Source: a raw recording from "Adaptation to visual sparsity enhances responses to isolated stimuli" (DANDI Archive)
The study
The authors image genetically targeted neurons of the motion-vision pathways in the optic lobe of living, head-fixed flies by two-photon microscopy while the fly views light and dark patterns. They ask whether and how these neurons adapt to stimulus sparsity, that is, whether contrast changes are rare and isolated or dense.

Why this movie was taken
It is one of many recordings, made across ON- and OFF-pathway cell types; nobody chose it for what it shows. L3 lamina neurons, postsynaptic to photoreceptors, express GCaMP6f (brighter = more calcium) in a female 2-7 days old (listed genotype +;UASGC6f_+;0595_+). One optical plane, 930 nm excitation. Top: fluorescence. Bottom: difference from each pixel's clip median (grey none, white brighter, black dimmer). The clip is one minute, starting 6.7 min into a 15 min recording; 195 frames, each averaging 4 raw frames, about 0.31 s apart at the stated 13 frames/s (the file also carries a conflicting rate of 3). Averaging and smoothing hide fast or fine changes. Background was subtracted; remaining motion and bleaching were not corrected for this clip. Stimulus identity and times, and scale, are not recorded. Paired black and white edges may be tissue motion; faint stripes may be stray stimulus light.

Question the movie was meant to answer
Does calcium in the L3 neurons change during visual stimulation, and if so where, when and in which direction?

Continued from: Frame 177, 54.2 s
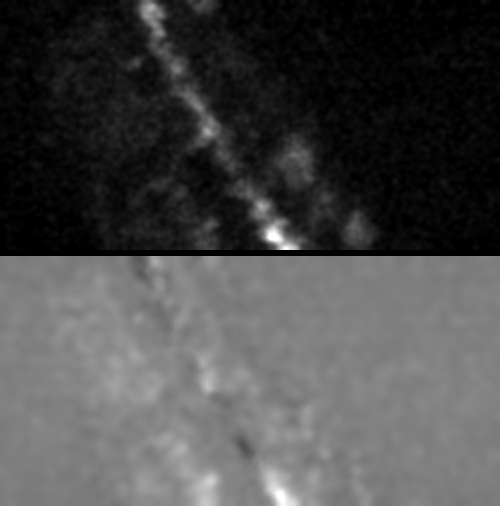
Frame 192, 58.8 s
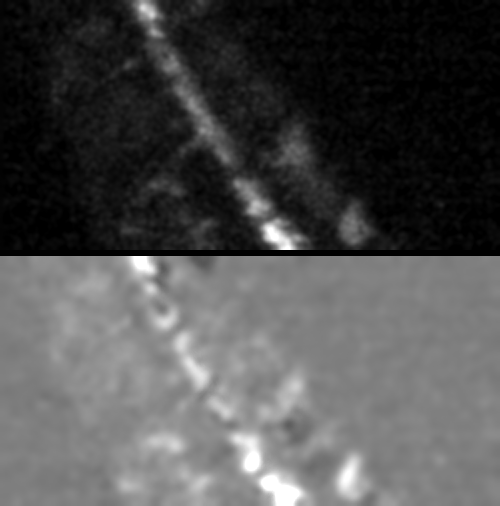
The L3 terminals hold raised calcium in two bouts separated by a short shallow low. GCaMP6f rises in the upper and middle row at 54.5-55.1 s, with the terminal with the side spur more than half above its median, eases by 55.7 s, and falls to 10-20% below median in the upper and middle row at 56.0-56.3 s, while the lowest terminals stay near median. It then climbs again from 56.6 s, reaching 20-45% above median across the row at 57.8 s.

Two dark periods with brief light between them could do this, with little histamine release leaving L3 depolarized and calcium still entering. The shallow low comes about 4 s after the fall at 52.0 s, like several earlier intervals, but it is too weak to establish a rhythm. The spur's straight process brightens with its terminal at 57.2-57.8 s; if it is that cell's axon, calcium may be rising there too.

From 58.2 s displacement dominates. The straight process fades, a curved patch appears, the row's beading changes, and the rounded structures, steady until now, gain bright and dark regions, the lowest of them brightening by over 60% by 58.8 s. Sideways and probably depth displacement make this final brightness unreliable as a calcium signal.

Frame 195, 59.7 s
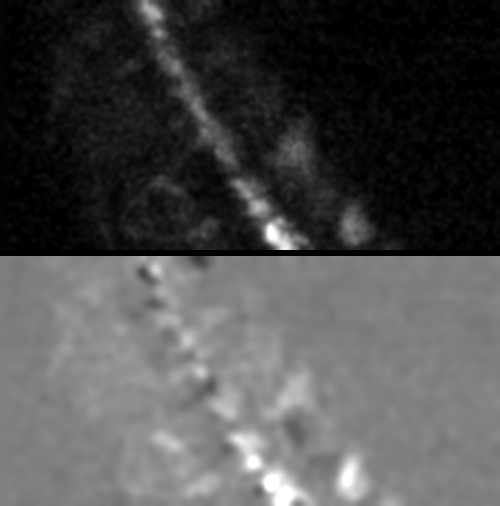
The upper and middle L3 terminals lose much of their apparent calcium rise within about 0.6 s, while the lower row stays some 35-55% raised throughout. GCaMP6f is still above median in much of the upper and middle row at 59.1 s. By 59.4 s it is mixed, with the upper end and the spur terminal at about median, a small dark patch at the spur's base, and the terminals between them still about a fifth raised.

Light on the upper columns alone could hyperpolarize those L3 cells and leave the lower terminals depolarized, but displacement explains this split better. The upper row's dark flank swaps sides between 59.1 and 59.4 s, so the tissue moves sideways. The spur's process reappears at 59.1 s and then fades, leaving a faint ring-like profile by 59.7 s, which suggests a depth change. The rounded structures keep their paired bright and dark regions, so the tissue has probably not returned to its usual position. The lower row's persistent brightness may therefore come from different parts of terminals entering the plane, rather than from sustained calcium.

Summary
L3 neurons carry luminance from lamina to medulla. From other work, light makes photoreceptors release histamine, which hyperpolarizes L3 and lowers calcium in its terminals; darkness does the reverse.

In this movie the probable row of M3 terminals swung repeatedly above and below its median GCaMP6f level. Brief shared rises came at 0.3-0.6, 4.9, 15.1, 34.8 and 36.6 s, each largely lost within about 0.6 s. Longer, interrupted elevations ran from about 22.5 to 29 s, 40.9 to 43.1 s, 45.8 to 46.8 s, and 54.5 to 57.8 s with a shallow low at 56.0-56.3 s. Shared lows came at 1.5-1.8, 3.4, 7.7-11.1, 17.2, 19.4-20.3, 29.5, 36.0, 40.0-40.3, 44.0, 47.7 and 52.0-53.8 s, the last being the deepest, a plateau of about 1.5 s. The terminal with the side spur usually changed most.

These swings fit changing light on many columns. Diffuse signal and processes on the spur side rise and fall with the row, which could be focus movement. But they do the same in two other L3 recordings, and here the rounded structures keep their pattern and mostly stay within about 15% until 58 s, so a large change of depth is unlikely before then. From 58.2 s displacement dominated and the rounded structures changed too. No firm rhythm held throughout.

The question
Partly. GCaMP6f in the putative L3 terminals changes in both directions, but the movie cannot tie this to visual stimulation because stimulus times are missing.

The strongest candidate is the decrease at 52.0-53.8 s: nearly the whole row dims, by about half at the spur terminal, holds, and recovers in one step, without a lasting sideways shift and with the rounded structures changing by only about a tenth. Those at 29.5 and 47.7 s are similar but briefer. The low at 19.4-20.3 s is as deep at the spur terminal but coincides with a sideways shift. The better increases are the spur terminal at 31.4-32.0 s and the upper-middle row at 48.6 and 49.5 s. The brief whole-row peaks are real brightening, but some end very fast for GCaMP6f, so movement may contribute; 59.7 s is mainly movement. Adaptation to sparsity cannot be judged.

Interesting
1. The terminals fall well below their usual level as well as rising above it (52.0-53.8 versus 36.6 s). L3 may hold tonic calcium, letting graded input signal both light and dark. Moderately plausible, though the clip median is not a true resting level and focus could mimic either direction. A calcium-insensitive second fluorophore, with timed light and dark steps, would test this.

2. The spur terminal usually changes most and sometimes acts apart from other terminals: it dims with its upper neighbours at 24.0-24.3 s, is raised at 31.4-32.0 s and leads at 36.3 s. Columns may differ in input or gain, or a feature may cross visual space. Low to moderate confidence, because an attached process makes this site focus-sensitive. Mapping each terminal's receptive field with volumetric imaging would separate these.

3. Some states last a second or more (45.8-46.8 s, 52.0-53.8 s), while others vanish within 0.6 s. This could reflect stimulus duration; adaptation is less likely, since L3 calcium shows little of it in other work (PMC8967382). Brief peaks could also be the fly's movements shifting the tissue. Low confidence. Matched short and long steps, with the fly filmed, would tell.

